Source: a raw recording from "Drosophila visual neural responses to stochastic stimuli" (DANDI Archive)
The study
The authors alter ion channel expression in single cell types of the fly's motion-detection circuit and ask how the timing of their signals affects speed tuning. T4 (light edges) and T5 (dark edges) are direction-selective cells that compare signals from neighbouring points in space.

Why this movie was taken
It is one of many recordings in the collection, made to compare T4/T5 responses in manipulated and control flies; it was not chosen for its content. By its label it is a genetic control: Tm3 driver, no manipulation (female). The optic lobe of a living fly is imaged by two-photon microscopy (930 nm); T4 and T5 express GCaMP6f, brighter when calcium rises. Left: fluorescence at fixed contrast. Right: dF/F against each pixel's 25th percentile in this clip, -63.2% (black) to +314.0% (white). The clip covers 0 to 59.69 s, the first 780 of 12762 raw frames, four averaged per frame (about 0.31 s, assuming 13 Hz; the series header says 3 Hz). Scale and orientation are unrecorded. The session used visual stimuli, but what was shown, and when, is not stored. Stripes or uniform flicker are probably stray stimulus light. Stored frames appear motion-corrected: 41 strongly shifted raw frames were moved back, leaving possible black margins and jumps. Bleaching is uncorrected.

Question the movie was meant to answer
When and where does calcium change in T4 and T5 of a control fly during a visual-stimulus session?

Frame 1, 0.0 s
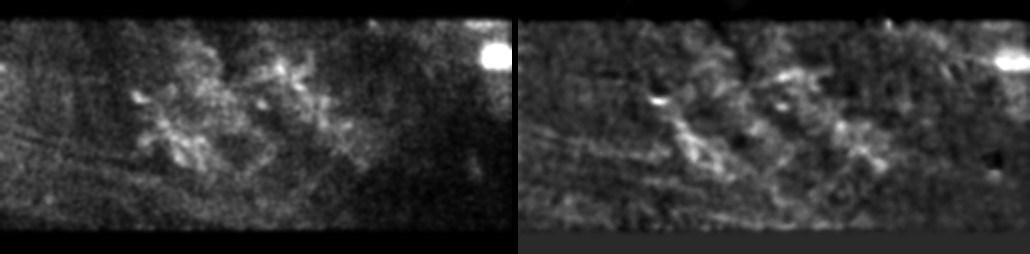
T4 and T5 neurons give the fly its first direction-selective motion signals. T4 dendrites in the medulla collect light-edge signals from Mi1, Tm3 and other inputs, while T5 dendrites in the lobula collect dark-edge signals from a separate set of Tm cells. Each cell compares inputs with different timing from neighbouring points in space, so it depolarises most when an edge moves its preferred way. Calcium then enters, and GCaMP6f brightens. In other work, axons of the four T4 and T5 subtypes sort by preferred direction into four lobula plate layers. Here the Tm3 driver comes without a manipulation, so T4's inputs should have normal timing, giving the baseline for speed tuning.

Labelled neurites form two patchy, oblique bands with dimmer tissue between them, probably T4/T5 terminals in lobula plate layers, though one plane cannot assign layer or cell type. Parts of both bands already sit above their own low-activity level, consistent with calcium raised in some terminals by a stimulus or spontaneous input. Slight displacement or less bleaching at the start could also contribute. The intense body at the tissue edge is unidentified, and its flattened dF/F patch suggests movement, so I would not read it as a neural response.

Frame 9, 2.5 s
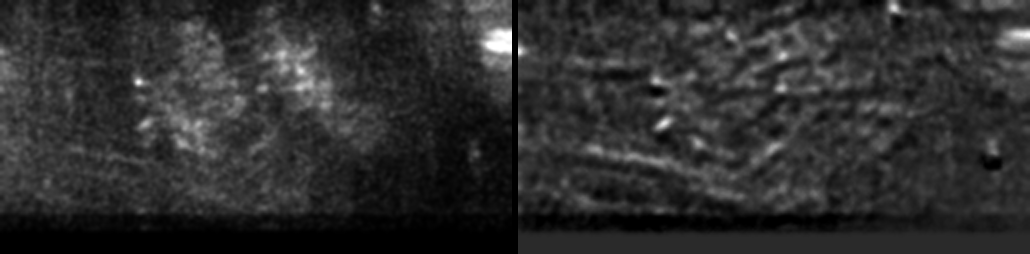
The terminals show no clear new calcium response here; the signal they began with drains away gradually. Followed relative to the tissue itself, both bands lose about a quarter to a half of their starting excess by 2.5 s, in a smooth decline with no separate event in any terminal. Calcium being pumped out of some T4/T5 axons could do this. However, the edge body and the tissue beside the bands fade over the same seconds, so bleaching or a slow settling of the brain in depth is at least as likely.

At 2.5 s the bands, the small bright spot beside them and the edge body have all shifted together, and paired bright and dark outlines replace the patchy dF/F. The frame's black border shifts by nearly as much as the tissue, so this is probably mostly a jump in frame alignment, with only a little real brain motion. The bright lines along the lower neurites are therefore not activity. Both bands remain visible in raw fluorescence, so their fading dF/F does not show that the terminals went silent.

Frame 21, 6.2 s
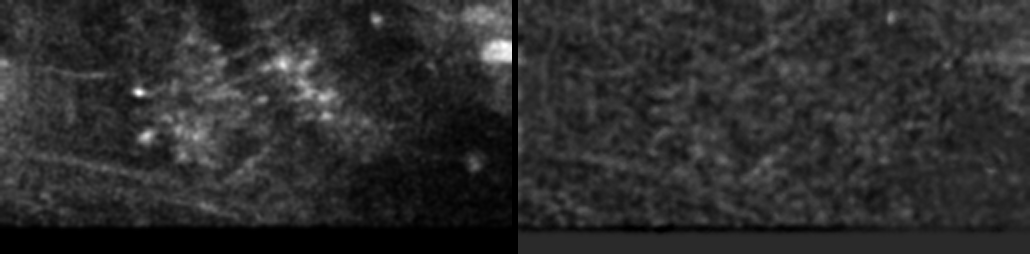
T4/T5 calcium stays low and no terminal responds, while the starting excess keeps fading. Allowing for displacement, the excess in both bands declines smoothly to about a quarter to a third of its initial size by 6.2 s. The edge body roughly halves over the same time, so this shared fade need not be calcium leaving axons; bleaching or a slowly settling focal plane would also produce it.

The terminals, fine neurites and edge body jump together at 2.5 s and 3.1-3.4 s, return by 3.7 s, jump again at 4.3 s and ease back through 4.9-5.5 s. The frame's black border makes most of each jump with them, so uneven motion correction is the likelier main cause, with smaller movements of the brain underneath. The streaks vanish on each return, so they are not calcium signals.

With the tissue realigned at 3.7 and 6.2 s, neither band stands out. The bands' persistent raw fluorescence is probably mostly resting GCaMP6f, and there is no evidence of strong motion drive here.

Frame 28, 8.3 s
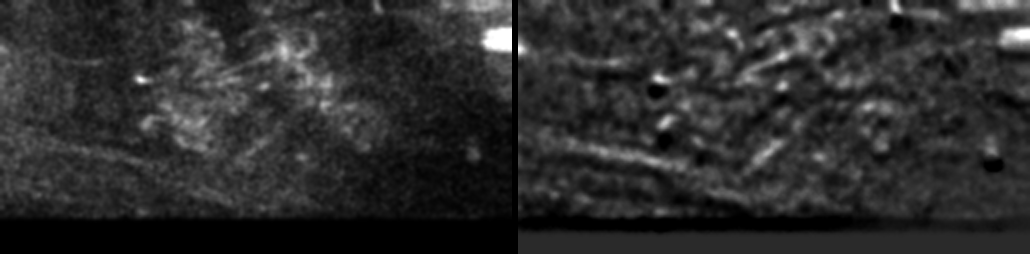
T4/T5 calcium stays near its low-activity level throughout, and the apparent change at 8.3 s is one of position. While the tissue is nearly aligned, the faint excess in the outer band at 6.5 and 7.4 s is little larger than frame-to-frame flicker. It could be weak activity in a few terminals, but shows no sustained response such as strong preferred-direction motion should evoke.

A small displacement at 8.0 s grows by 8.3 s, carrying both bands, the fine neurites, the isolated spots and the edge body the same way, and the frame's black border goes most of the way with them. Each spot gains a bright side and a dark side, so the vivid dF/F streaks report position, and the jump probably comes mostly from frame alignment. A thin neurite between the bands sharpens at the same time, so the brain may also have moved slightly in depth. Followed relative to the tissue, the terminals are almost unchanged at 8.3 s.

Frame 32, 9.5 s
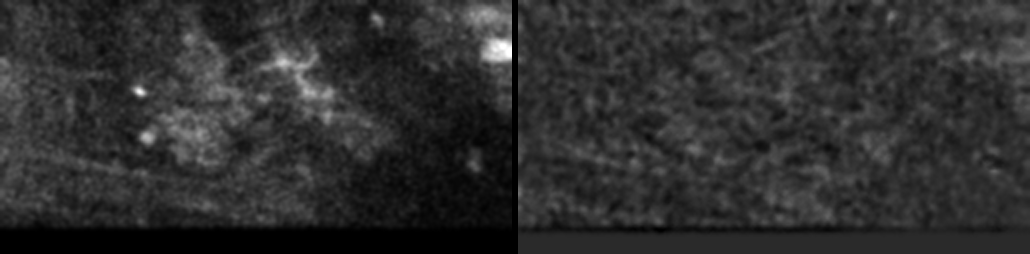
T4/T5 terminals show no calcium response as the tissue returns to register. The return is not smooth. At 8.6 s the bands blur and the isolated spot beside them smears into a streak, so images with differing positions were probably averaged in that frame. The tissue is nearly back at 8.9 s, shifts slightly again at 9.2 s and realigns by 9.5 s. The thin oblique neurites between and below the bands, crisp at 8.3 s, weaken afterwards, which leaves room for a small change in depth.

At 9.5 s the outer band's branches are bright in raw fluorescence but barely above their low-activity level, so they are probably resting GCaMP6f rather than new calcium. Meanwhile the background in tissue-free areas begins to climb at about 9 s. This is probably stray light from a brightening stimulus screen, and so the first hint of when the stimulus changes; no terminal in view has answered it yet.

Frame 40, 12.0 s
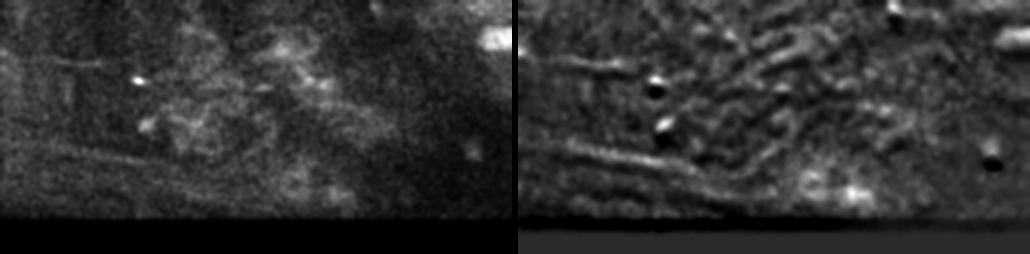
A small group of neurites near the lower tissue border gives the first convincing local calcium rise, while both T4/T5 bands stay near their low-activity level. It comes as the uniform background keeps brightening, probably stray light from a screen growing lighter, so a light edge reaching this part of the eye's view could be driving T4 cells. Two other control flies also respond strongly at about 10-12 s of their sessions, which favours a visual cause over spontaneous firing or focus.

A faint spot near the lower end of the outer band comes and goes at 10.2 and 11.1 s. The strong patch at 11.7 s lies elsewhere, nearer the lower border, and is bright in raw fluorescence too, with the tissue well aligned. At 12.0 s the tissue is displaced and paired outlines appear, but relative to the neurites the signal has also advanced: it now has two parts, both nearer the inner band, one of them ring-like. That suits neighbouring neurites being recruited as earlier ones let go of their calcium. Whether they belong to T4 or T5 cannot be told from one plane.

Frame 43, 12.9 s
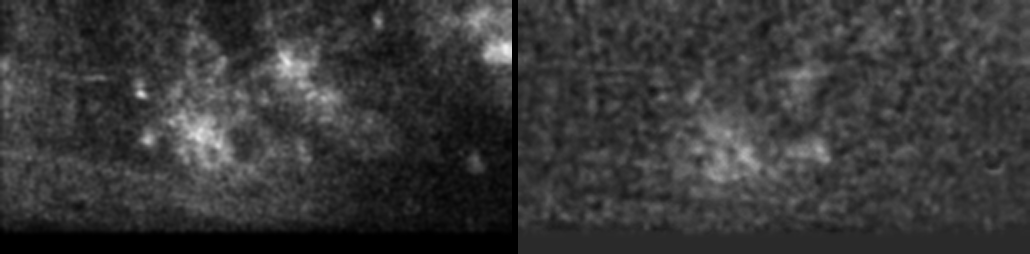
Calcium rises in successive places, spreading from the neurites near the lower tissue border into the inner T4/T5 band. At 12.0 s the border patch and its ring-like neighbour are bright; by 12.3 s neurites closer to the inner band have taken over; by 12.6 s the response breaks into several patches reaching the band's lower end. This order holds when positions are taken relative to the tissue, so displacement cannot carry the signal along. At 12.9 s the tissue has realigned, and the band's lower end remains diffusely raised, with weaker excess beside it and in the upper outer band.

T4/T5 axons keep a map of visual space, so an edge crossing the scene should recruit neighbours in turn like this, each then clearing its calcium. The background is still brightening, probably with stray screen light, so a light edge acting through T4 is the best guess. Changing depth could add to it, but would not readily produce so steady an advance.

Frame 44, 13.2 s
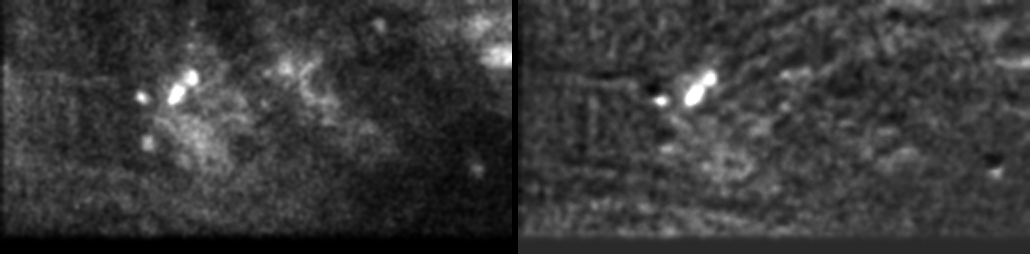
The advancing calcium signal reaches the upper side of the inner band, where two adjoining compact profiles beside the isolated spot become intensely bright within one 0.3 s frame, exceeding the top of the dF/F scale. Neither stood out at 12.9 s. Two swellings of one axon, or neighbouring terminals, have probably depolarised strongly, and GCaMP6f can brighten that fast. Meanwhile the diffuse rise at the band's lower end weakens as calcium is cleared there.

The tissue has shifted slightly, giving the isolated spots paired dark and bright edges, but no equally bright profile lay nearby to be carried in. A thin branching neurite sharpens in the outer band, so some change of depth is possible. Such compact, isolated brightness is no argument against calcium: in other control flies too, thin neurites and swellings that are almost invisible at rest light up this way during responses. The order, from border to lower band to upper side, continues the course expected of an edge crossing the map.

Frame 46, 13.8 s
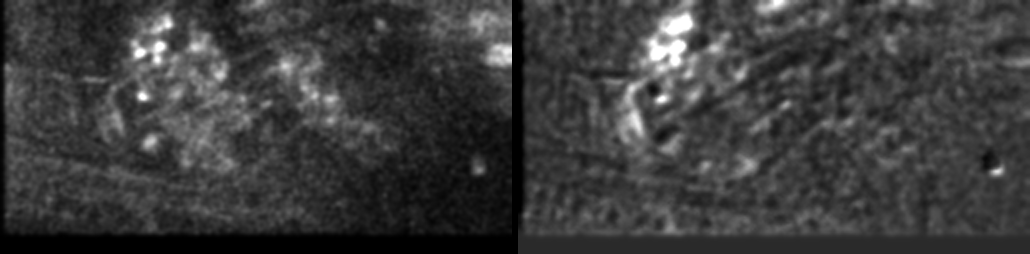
Bright calcium signals keep moving along the inner T4/T5 band, as neighbouring terminals would if they were excited in turn and then cleared. The two intense profiles dim after 13.5 s, while a diffuse rise appears just above them. By 13.8 s they are almost gone, and a cluster of compact profiles blazes farther up the band, probably axon swellings. Fading over about 0.6 s is plausible for GCaMP6f. The isolated spots keep a nearly constant offset, so sideways motion cannot explain the handover, and this changing cluster rules against a single drifting body.

The order, from lower border to top of the band, fits an edge crossing the retinotopic map, although the outer band does not join in strongly. The background glow is levelling off, as if the screen had become almost fully bright. A hooked neurite also brightens beside the isolated spots and seems to lead toward the cluster; calcium may have filled one cell's process. Fine oblique neurites sharpen too, so a small change of depth may contribute, but alone it would not explain the steady order.

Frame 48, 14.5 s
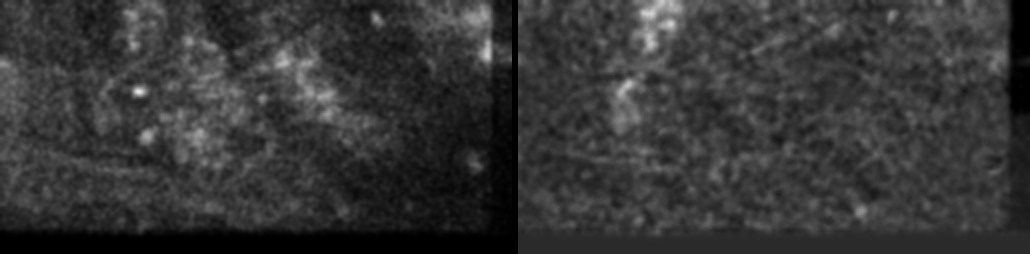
Calcium in the cluster at the top of the inner band and in the hooked neurite now looks real, and it falls quickly once excitation ends. By 14.2 s the tissue has realigned: the isolated spots lose most of their paired edges and the oblique streaks vanish, yet the cluster and the hook, with its forked lower end, stay intense while most of both bands sits near its low-activity level. By 14.5 s both have dimmed sharply, also in raw fluorescence, leaving a moderate residue. A drop this fast suits calcium extrusion and GCaMP6f unbinding.

Fading together, and lying almost end to end, they could be parts of one T4/T5 cell, or of a few excited together; the fork may be branches or the rim of a cell body. This weakens motion in depth as the main cause, though a thin neurite sharpening near the outer band at 14.5 s suggests some focal change. The handover stops at the edge of the imaged field, so whether it continued beyond is unknown.

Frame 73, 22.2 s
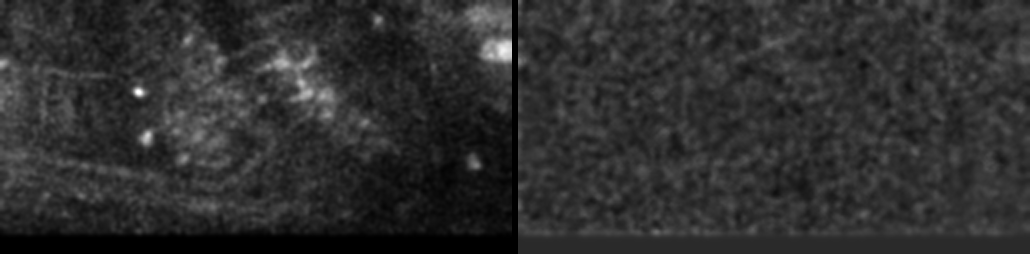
The T4/T5 terminals return to low calcium and stay there for about seven seconds. The cluster at the top of the inner band and the hooked neurite are fading at 14.8 s and have lost nearly all their excess by 15.1-15.4 s; from then to 22.2 s neither band rises above flicker. Calcium clearance and GCaMP6f unbinding explain a loss over about one second. The cluster and hook leave no obvious resting profile, but axons with little resting calcium are expected to be dim: in other control flies neurites also appear only while they respond. The frames at 14.2 and 14.5 s carry a black margin from a large correction, so their positions are less secure, yet the cluster is also there before and after them.

Brief streaks along the neurites at 15.7 and 19.7 s are small displacements. Both bands still show resting GCaMP6f, so the labelled cells are in view. The background glow stays high and steady from about 15 to 20 s, probably a screen now evenly bright. Direction-selective cells need change moving across their inputs rather than brightness itself, so this quiet suits T4/T5. The glow then starts to fall before 22 s, without a response yet.

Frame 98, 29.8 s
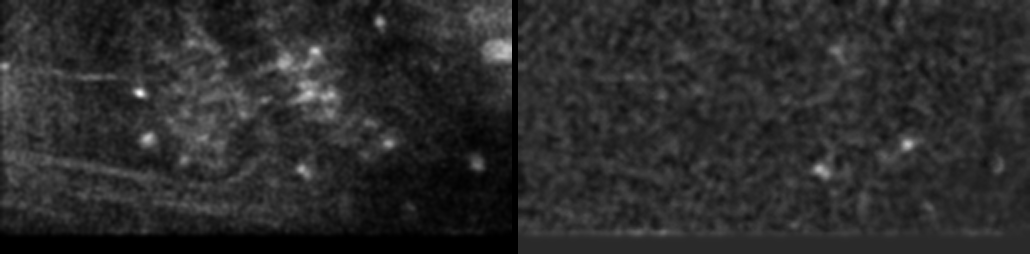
A second, weaker wave of calcium crosses the T4/T5 neurites in the same order as the one at 11.7-14.2 s. A compact profile near the lower border leads at 23.4-23.7 s, diffuse excess reaches the lower inner band at 24.0-24.6 s and touches the outer band at 24.6-24.9 s, and the upper end of the inner band becomes intense at 25.8-26.2 s. The tissue is displaced from 24.0 to 24.6 s, but the order survives when positions are taken relative to it. This time the background glow is falling, probably because the screen is darkening, so a dark edge moving the same way across the retinotopic map is the best explanation, with T5 cells the likely responders.

The upper patch is bright in raw fluorescence too, loses most of its excess by 27.4-27.7 s and is near its low level by 29.8 s. That outlasts a brief GCaMP6f transient, so excitation probably tapered off.

Two other compact profiles, at and beside the lower end of the outer band, light up from about 28 s and stay in place to 29.8 s, one weakening as the other strengthens. The background is by then low and steady, so they could be spontaneous activity in separate swellings; focal change is possible.

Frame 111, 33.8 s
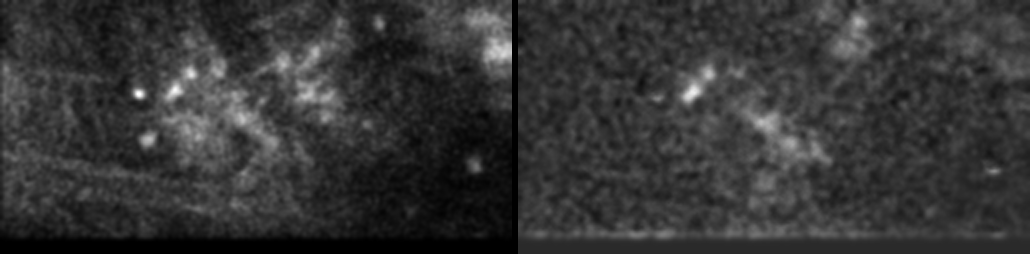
Calcium sweeps through successive groups of T4/T5 neurites within about a second, this time in the reverse order of the two earlier waves. The two compact profiles near the outer band's lower end fade first, one by 32.0 s and the other by 32.6 s. A striated patch then brightens beyond the isolated spots at 32.6 s, and swellings at the top of the inner band exceed the dF/F scale at 32.9 s. Activity passes down into the inner band at 33.2-33.5 s, and by 33.8 s it occupies paired profiles beside an isolated spot, the inner band's side facing the outer band, and the outer band's top.

Small shared shifts of the tissue cannot explain this course. The background brightens over the same seconds, probably with stray screen light, so a light edge crossing the retinotopic map the opposite way fits best, with T4 cells the likely responders. The pair lies exactly where one lit up at 13.2 s and has the same shape, so the same structure is probably excited on both passes. If so, it is either not strictly direction-selective or contains terminals of more than one cell.

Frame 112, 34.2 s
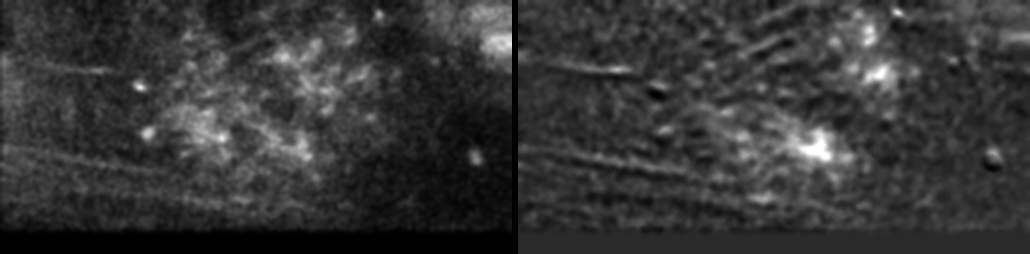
Calcium keeps rising in new groups of T4/T5 neurites while the groups active just before go quiet, carrying the wave on toward and into the outer band. The paired profiles beside the isolated spot lose their excess within 0.3 s and disappear from raw fluorescence. The inner band's side facing the outer band, moderately raised at 33.8 s, is now most intense at its lower end, and a second patch lights up in the outer band below its already active top.

The tissue is displaced slightly, with the frame's black border moving much the same amount, so this is probably largely an alignment jump and far too small to carry the pair to either new site. Both patches are also brighter in raw fluorescence, and the background is still brightening, so neighbouring terminals are probably being driven in turn by the same moving light edge. This is the clearest joint activity of both bands so far. Thin neurites sharpen away from the bands, so a small change of depth may add to the pair's abrupt loss.

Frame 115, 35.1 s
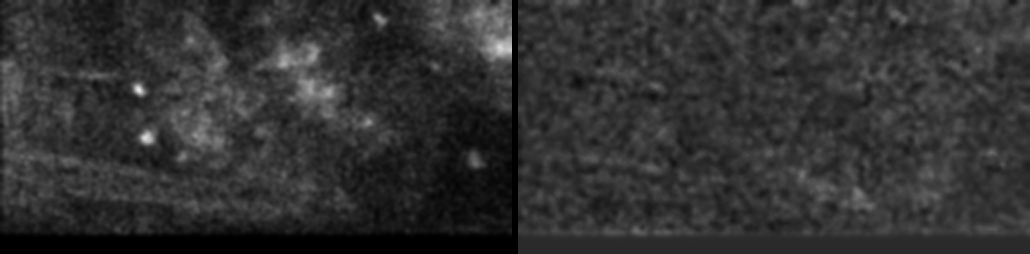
Calcium signals in both T4/T5 bands move on to neighbouring neurites and then collapse, leaving the terminals quiet by 35.1 s. At 34.5 s the intense outer-band patch gives way to compact profiles on that band's far side, while the lower inner-band patch breaks up and extends the same way. By 34.8 s only weak, diffuse excess remains, displaced farther along the same course, and by 35.1 s just a faint trace is left near the lower border below the outer band.

This completes an orderly passage of about 2.5 s from the far side of the isolated spots at 32.6 s to the lower border, close to where the wave of 11.7 s began. The steady advance holds relative to the tissue, and the background brightens throughout, so a light edge crossing the retinotopic map is the best account. Two other control flies also respond strongly at about 34-35 s of their sessions. The steep fall suits calcium clearance and GCaMP6f unbinding, although a curved neurite disappears too, so a small change of depth may contribute. That several active profiles are dim at rest fits axons with low resting calcium.

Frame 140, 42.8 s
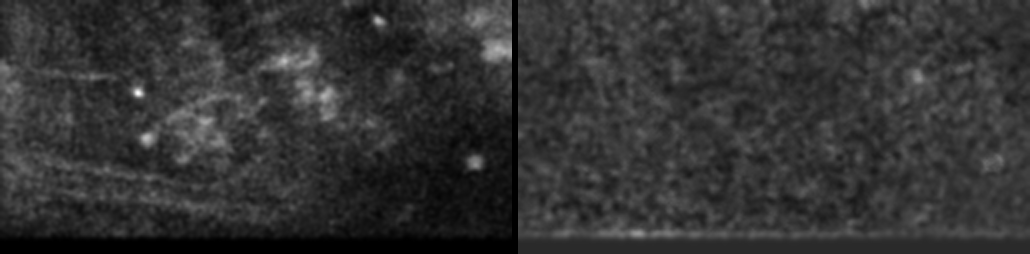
One last group of T4/T5 neurites fires before a long quiet. A cluster of compact profiles at the top of the inner band lights up at 35.4 s, exceeds the top of the dF/F scale at 35.7 s, dims by 36.0 s and is gone by 36.3 s. The tissue is well aligned throughout and the profiles are bright in raw fluorescence, so this is a convincing calcium transient of under a second in a few axon swellings. It lies where swellings blazed at 32.9 s and has a similar form, so probably the same neurites fire again. A repeated local drive or a spontaneous discharge could do this.

The faint trace below the outer band fades over the same time. From 36.3 to 42.8 s neither band rises above flicker, while the background glow finishes rising and then stays high. An evenly bright screen would offer no moving edge, so quiet terminals are expected. Resting GCaMP6f still outlines both bands.

A small, faint spot between the outer band and the edge body is present from 40.3 s through 42.8 s. It could be weak calcium in one neurite, but the isolated round body beyond the bands also gains a faint rim, so a slow shift in position or depth is at least as likely.

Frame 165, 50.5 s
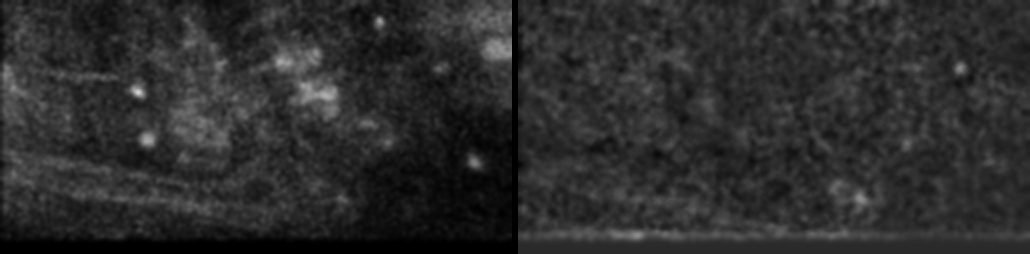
A weak, diffuse wave of calcium crosses T4/T5 neurites, in the same order as the one at 32.6-35.1 s. From about 44.9 s excess appears at the top of the inner band, by 45.2-45.8 s it spans that region and tissue toward the outer band, and by 46.5 s it has moved to the outer band and below its lower end. At 46.8-47.4 s it fades along the outer band's far side, and by 48.0 s little is left. The isolated spots barely move, and the background is falling, probably as the screen darkens. A dark edge moving across the retinotopic map is therefore the best explanation, with T5 cells the likely responders. It is weaker than the waves that accompanied brightening.

A small patch below the outer band's lower end then lasts from 48.0 to 50.5 s, becoming a bright profile beside a fainter ring-like one, and is faintly visible in raw fluorescence. Sustained calcium in a few neurites, or a cell body entering focus, would both fit.

The small spot noted earlier weakens as another nearer the edge body brightens and rounds up through 50.5 s; with the round body's changing outline, slow focal drift looks likelier than activity.

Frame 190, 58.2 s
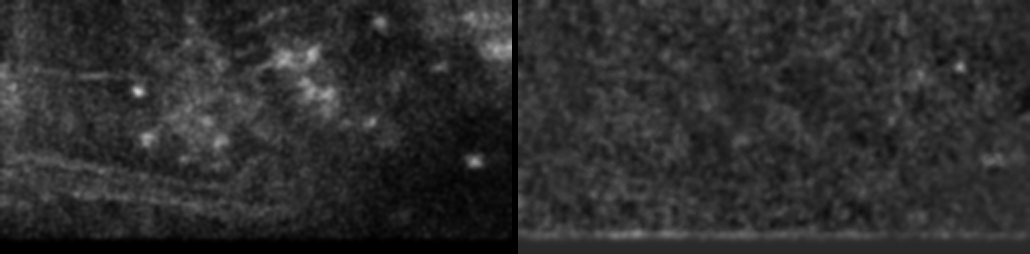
The last active neurites go quiet, and both T4/T5 bands stay near low calcium to 58.2 s. The patch below the outer band's lower end is dimmer and blurred at 51.7 s and gone by 52.9 s, its ring-like neighbour with it. Calcium clearance could explain a fall over one to two seconds, though a cell body or neurite leaving focus fits as well. Resting GCaMP6f still outlines the bands, so the cells are in view. The background glow is low and steady from about 51 to 56 s, probably an evenly dark screen with no edge to excite them, and starts to climb again at about 57 s without a response so far.

Near the edge body, the round spot persists, and the fainter spot first seen at about 40 s reappears on its outer-band side, clearest from 52.6 to 56 s and faint by 58.2 s. Its slow waxing and waning, with the isolated round body's rim still changing, suits focal drift better than visual drive, though weak, sustained calcium is possible. Streaks along the lower neurites at 51.7 and 54.2-56.9 s are small displacements.

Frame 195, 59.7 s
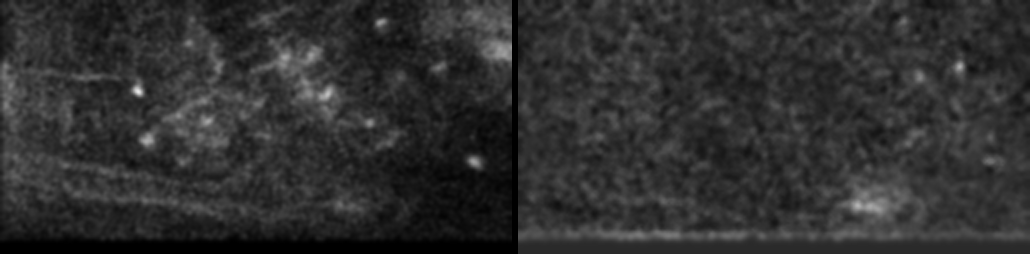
Calcium rises in a small group of neurites near the lower tissue border, below the outer band, while both T4/T5 bands stay near their low level. The site is quiet through 59.4 s, then at 59.7 s an elongated bright core with a diffuse halo appears, also visible in raw fluorescence. One 0.3 s frame is enough for GCaMP6f to report local depolarisation. Lower-neurite streaks at 58.8-59.4 s mark a small displacement that has largely settled by then, so sideways motion is a poor explanation; fine neurites in both bands sharpen, so a slight change in depth may contribute.

The place and shape match the patch at 11.7 s, and once again the background is brightening, probably with stray screen light. This is therefore probably the start of another response to a light edge entering the same part of visual space, with T4 cells the likely drivers. Two other control flies also respond strongly at about 59-60 s. The clip ends before any spread or clearance could be seen. A smaller spot near the outer band's lower end, strongest at 59.4 s, emerges during the displacement and is more doubtful.

